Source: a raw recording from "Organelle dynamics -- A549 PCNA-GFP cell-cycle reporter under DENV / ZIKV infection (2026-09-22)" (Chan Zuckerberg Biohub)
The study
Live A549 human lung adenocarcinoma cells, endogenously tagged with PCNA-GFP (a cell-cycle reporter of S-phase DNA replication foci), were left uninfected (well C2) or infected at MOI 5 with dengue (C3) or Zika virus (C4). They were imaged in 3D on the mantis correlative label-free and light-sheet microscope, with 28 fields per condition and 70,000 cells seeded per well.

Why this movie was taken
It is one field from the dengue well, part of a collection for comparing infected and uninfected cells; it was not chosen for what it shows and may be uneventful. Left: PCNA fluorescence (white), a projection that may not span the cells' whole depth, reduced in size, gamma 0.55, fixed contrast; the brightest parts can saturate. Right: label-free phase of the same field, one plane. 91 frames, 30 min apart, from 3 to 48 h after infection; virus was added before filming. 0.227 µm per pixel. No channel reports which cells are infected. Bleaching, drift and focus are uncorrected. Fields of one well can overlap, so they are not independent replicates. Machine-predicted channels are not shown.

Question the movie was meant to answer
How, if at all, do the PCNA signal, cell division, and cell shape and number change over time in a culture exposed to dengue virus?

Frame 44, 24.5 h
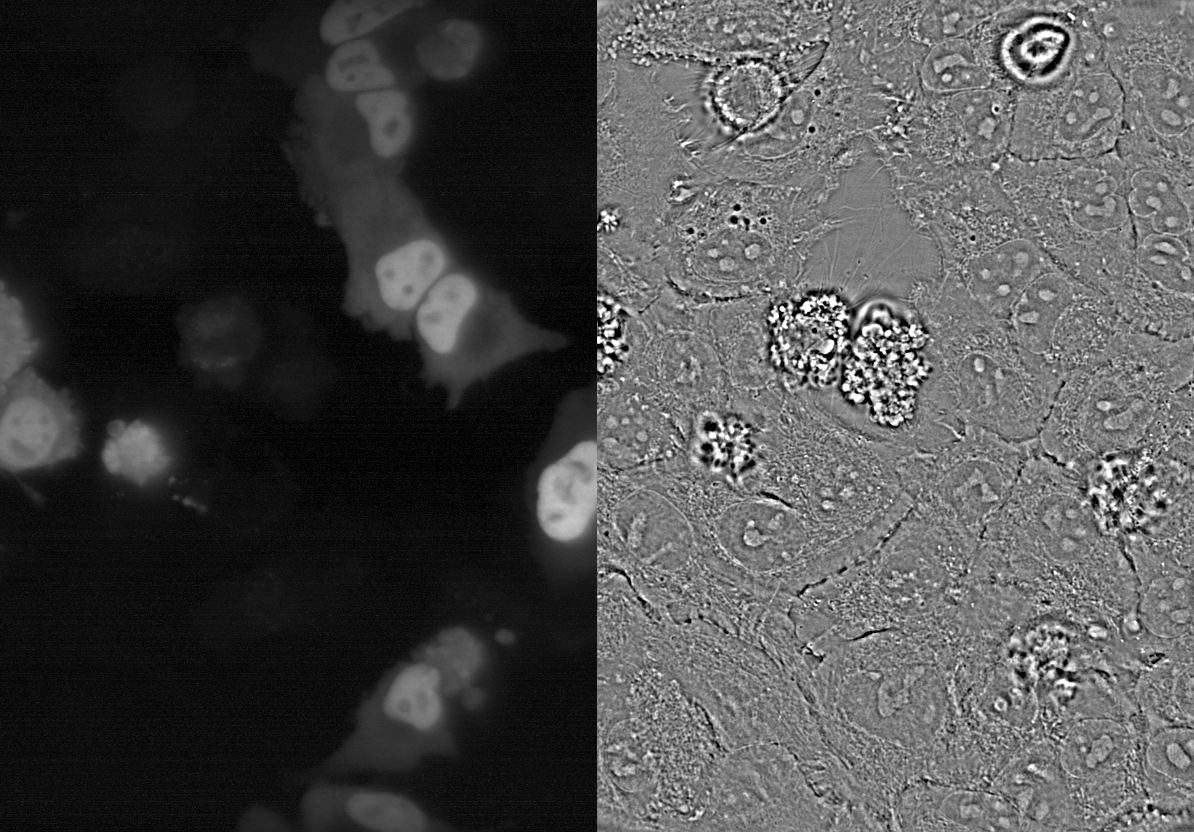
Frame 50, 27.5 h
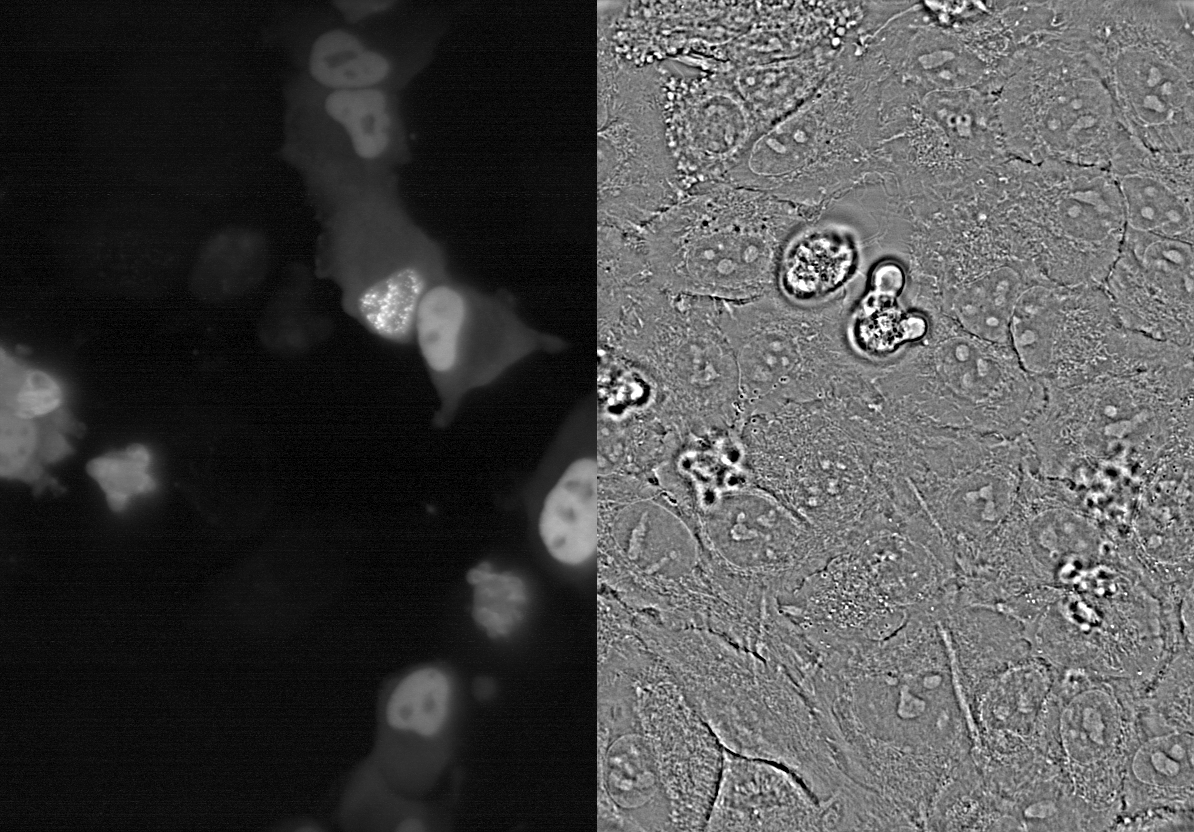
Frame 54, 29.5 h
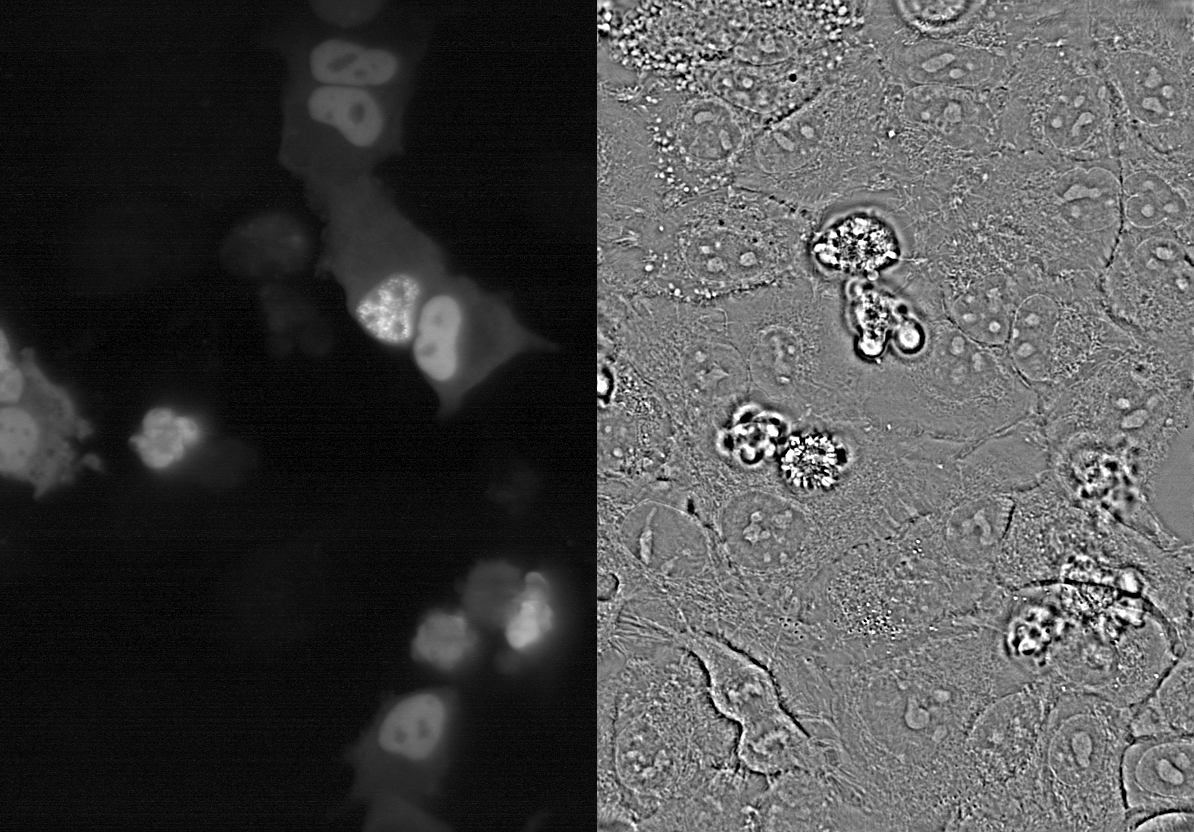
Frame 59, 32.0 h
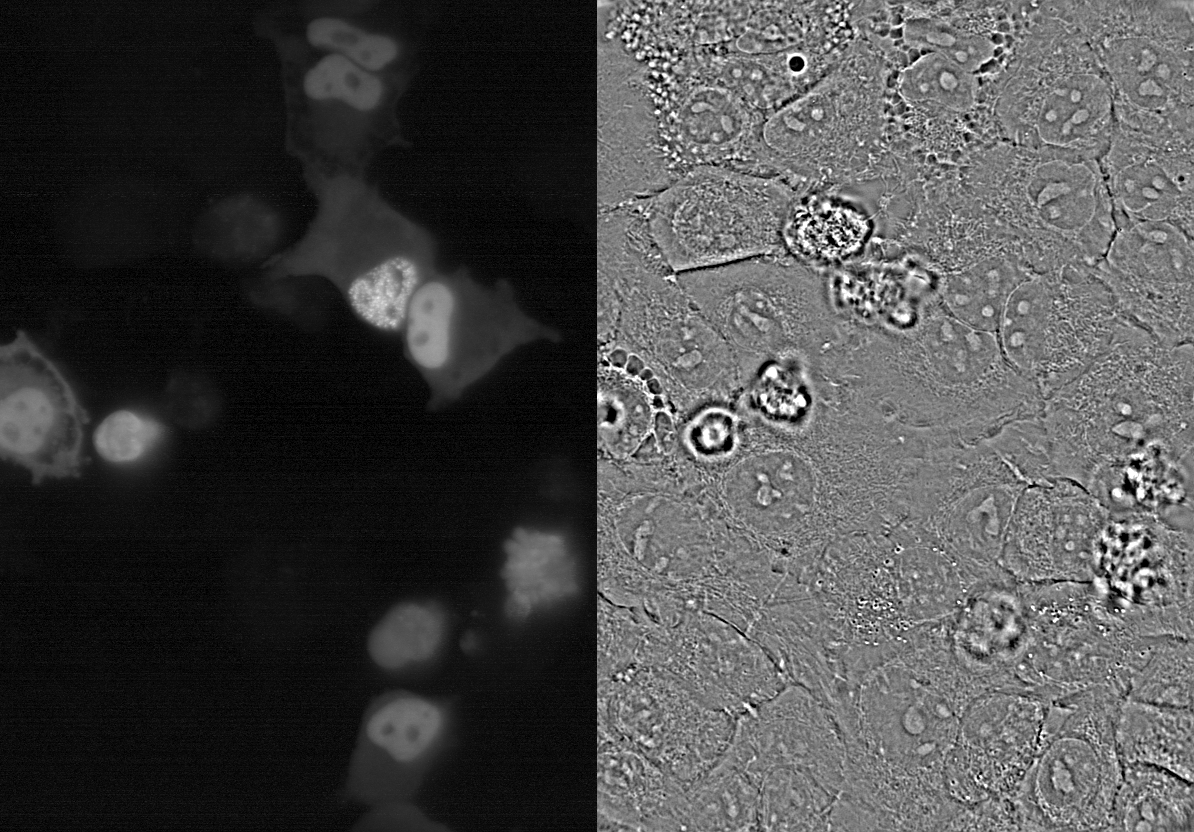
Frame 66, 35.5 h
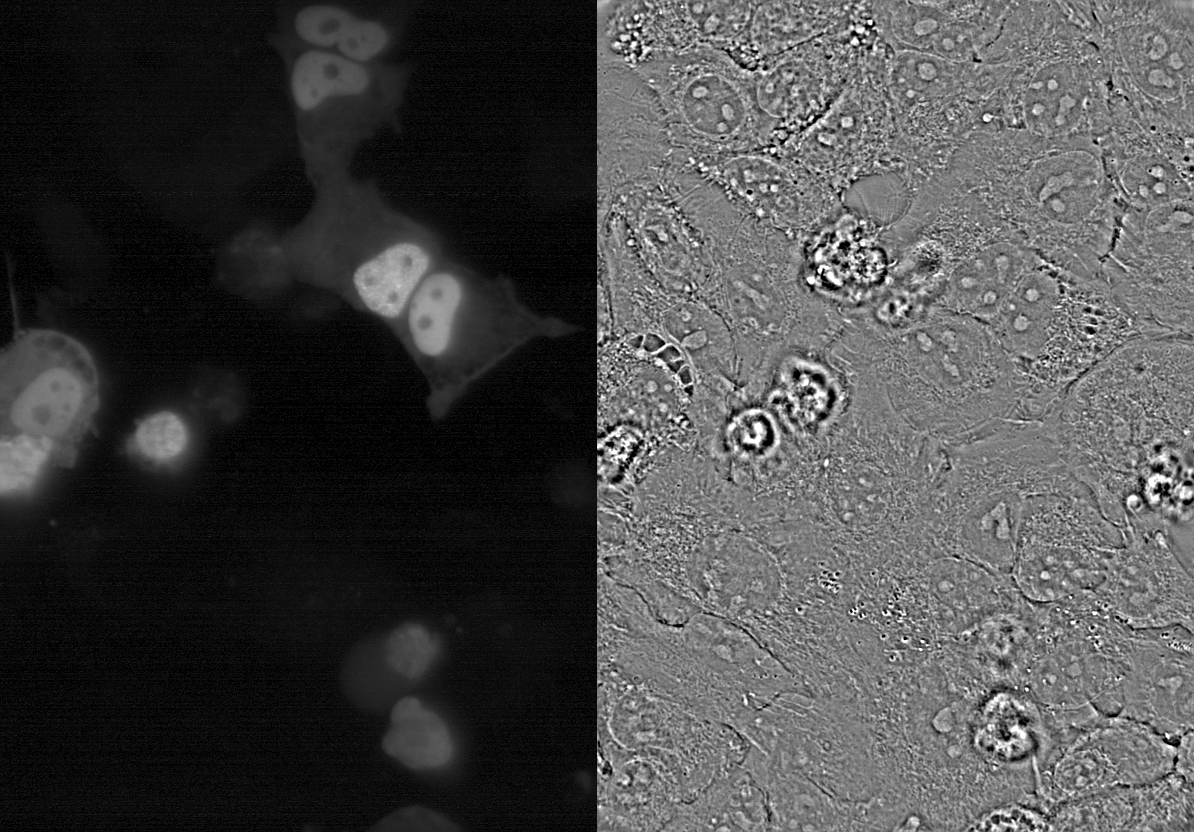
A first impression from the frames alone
Tagged cells are almost eliminated while most of the untagged sheet persists and keeps dividing. Frames: by 48 h one clearly intact tagged nucleus is left, whereas phase shows a largely continuous sheet with clear nuclei. Some cells with little or no PCNA signal also die. The notes report that uninfected tagged cells persist on the same schedule. Inference: endogenous tagging, or the clone carrying it, may be hypersensitive to infection, or the tagged clone may be more permissive to dengue than the dark cells. The difference could also be chance in one field.

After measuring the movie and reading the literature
Glowing cells vanish faster in virus wells
In virus-treated fields, 37 of 45 cells carrying the glowing replication marker were lost between 20 and 48 hours while the number of dark neighbours fell less, but because dark cells were still dividing and were not followed one by one, it is not shown that each glowing cell was more likely to die.

The deciding test, per-cell death in dark cells followed through births and field crossings, was not done; a last attempt to view the frames returned nothing. What follows compares net counts.

The culture is a mosaic in which a minority of cells carry PCNA-GFP. In the main dengue field 13 tagged nuclei were intact at 20.5 h and 1 of 13 at 48 h, while dark nuclei went from about 31 to 23. Many tagged cells blebbed and collapsed in sampled frames, though at least one left the field. Dark cells also died, and about three rounded as if in mitosis.

The direction repeats in all three other infected fields opened: dengue 0171 (7 to 0 tagged, 28 to 20 dark), dengue 0092 (13 to 5, 15 to 12) and Zika (12 to 2, about 10 to 10). In total 37 of 45 tagged nuclei were lost. In one uninfected field tagged nuclei rose from about 9 to 17, and bright GFP area rose in both uninfected fields. Bleaching, light dose alone or display drift is therefore unlikely. The incomplete projection and single phase plane could still bias the ratio.

Does each tagged cell die more readily? In the main field, equal risk would require about 21 dark births or arrivals, or 12 at the lower confidence limit; 0171 is similar (20, 9). In 0092 and Zika only about 6 and 8 are needed, which is plausible. Tests on net counts are significant in three of four fields. If end dark counts are 25% too high, 0092 loses any contrast (p=0.45); halving for siblings leaves only the main field below 0.05. The automated detector finds that corpses are not mainly green, although leaked corpses and granular living cells confound it. Counts were unblinded and there is one well per condition.

So the selective disappearance of tagged nuclei is seen in these fields; selective killing per cell is inferred; tag, clonal background, permissiveness and infection status are untested. A more vulnerable subset is my leading reading at about 40%, with counting bias and clustering together as likely.

The nearest papers opened show heritable differences in adenovirus susceptibility among A549 clones (PMC11542551) and flavivirus death depending on RIG-I in A549 (PMC7349056). A heterozygous PCNA tag behaved normally in RPE-1 (PMC5464964). The record has no paper. What remains new is only the within-well contrast, if it holds. The practical point is a caution: PCNA-based fate statistics may describe only the tagged minority. All 28 fields should be scored per cell in both classes, with viral antigen and caspase-3 staining.

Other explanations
1) Counting bias (about 28%): dark births, migration and lost corpses hide dark deaths. For: dark cells die and divide; corpses are not mainly green; 0092 is compatible with equal risk. Against: main and 0171 would need about 20 dark births or arrivals each (lower limits about 12 and 9).
2) Chance or sibling clustering in focal patches (about 15%). For: sister pairs, small n, one well. Against: same direction in four infected fields from two wells.
3) Tag, GFP or phototoxicity sensitising infected cells (about 10%): not separable from clone identity. Against light alone: tagged cells increase in uninfected field 0140 under the same filming.
4) Fading or leakage making living tagged cells look dark (about 7%): seen in 0171; most main-field cells looked dead.
5) Cycling cells more vulnerable: untested, because dark cells carry no cycle readout.

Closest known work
Nearest opened: PMC11542551 (passages read). Same: A549-derived clones differ heritably in virus susceptibility, with only minor cell-cycle effects. Differs: adenovirus, infection index, no death comparison in one well.
PMC7349056 (passages read). Same: genotype decides flavivirus-induced death in A549 (RIG-I knockout clones undergo ZIKV apoptosis, wild type largely spared). Differs: deliberate knockout, low MOI for the death assays, separate cultures.
PMC5464964 (passages read): one endogenous PCNA allele tagged in RPE-1, expression kinetics like the untagged allele. Differs: no virus.
PMC5086603 (abstract only): A549 subclones differ in hepatitis E virus replication. PMC5999218 (abstract only): subclone heterogeneity makes parental cells poor controls for edited clones. PMC12197577 (abstract only): review of Flaviviridae live imaging.
What would be new: tagged and dark A549 cells in one well faring differently under dengue and Zika, if per-cell tracking confirms it.

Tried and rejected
Bleaching or drift: uninfected bright-GFP area rises on the same schedule. Saturation: <=6e-5 of pixels in the first frames printed (output was cut before Zika, and for later frames of 0213).
Projection: the fluorescence may not span the full depth and phase is one plane. A tagged corpse lifted out of the projected depth could be missed, and dark nuclei or corpses out of the phase plane could be missed, biasing either count. A purely optical cause is unlikely because uninfected fields show no tagged loss, but it could alter the tagged/dark ratio. Fixed contrast and the >45 cut can reclassify dim tagged cells. Viewing sampled frames misses short events such as mitoses.
Dead-body detector: reported, but not a valid per-cell ratio. Contours in checks did not draw (scaling error) and were redone. Checks returned no pictures. Lineage tracking of dark cells not done; dengue 0020 and 0008 and control 0080 not opened.

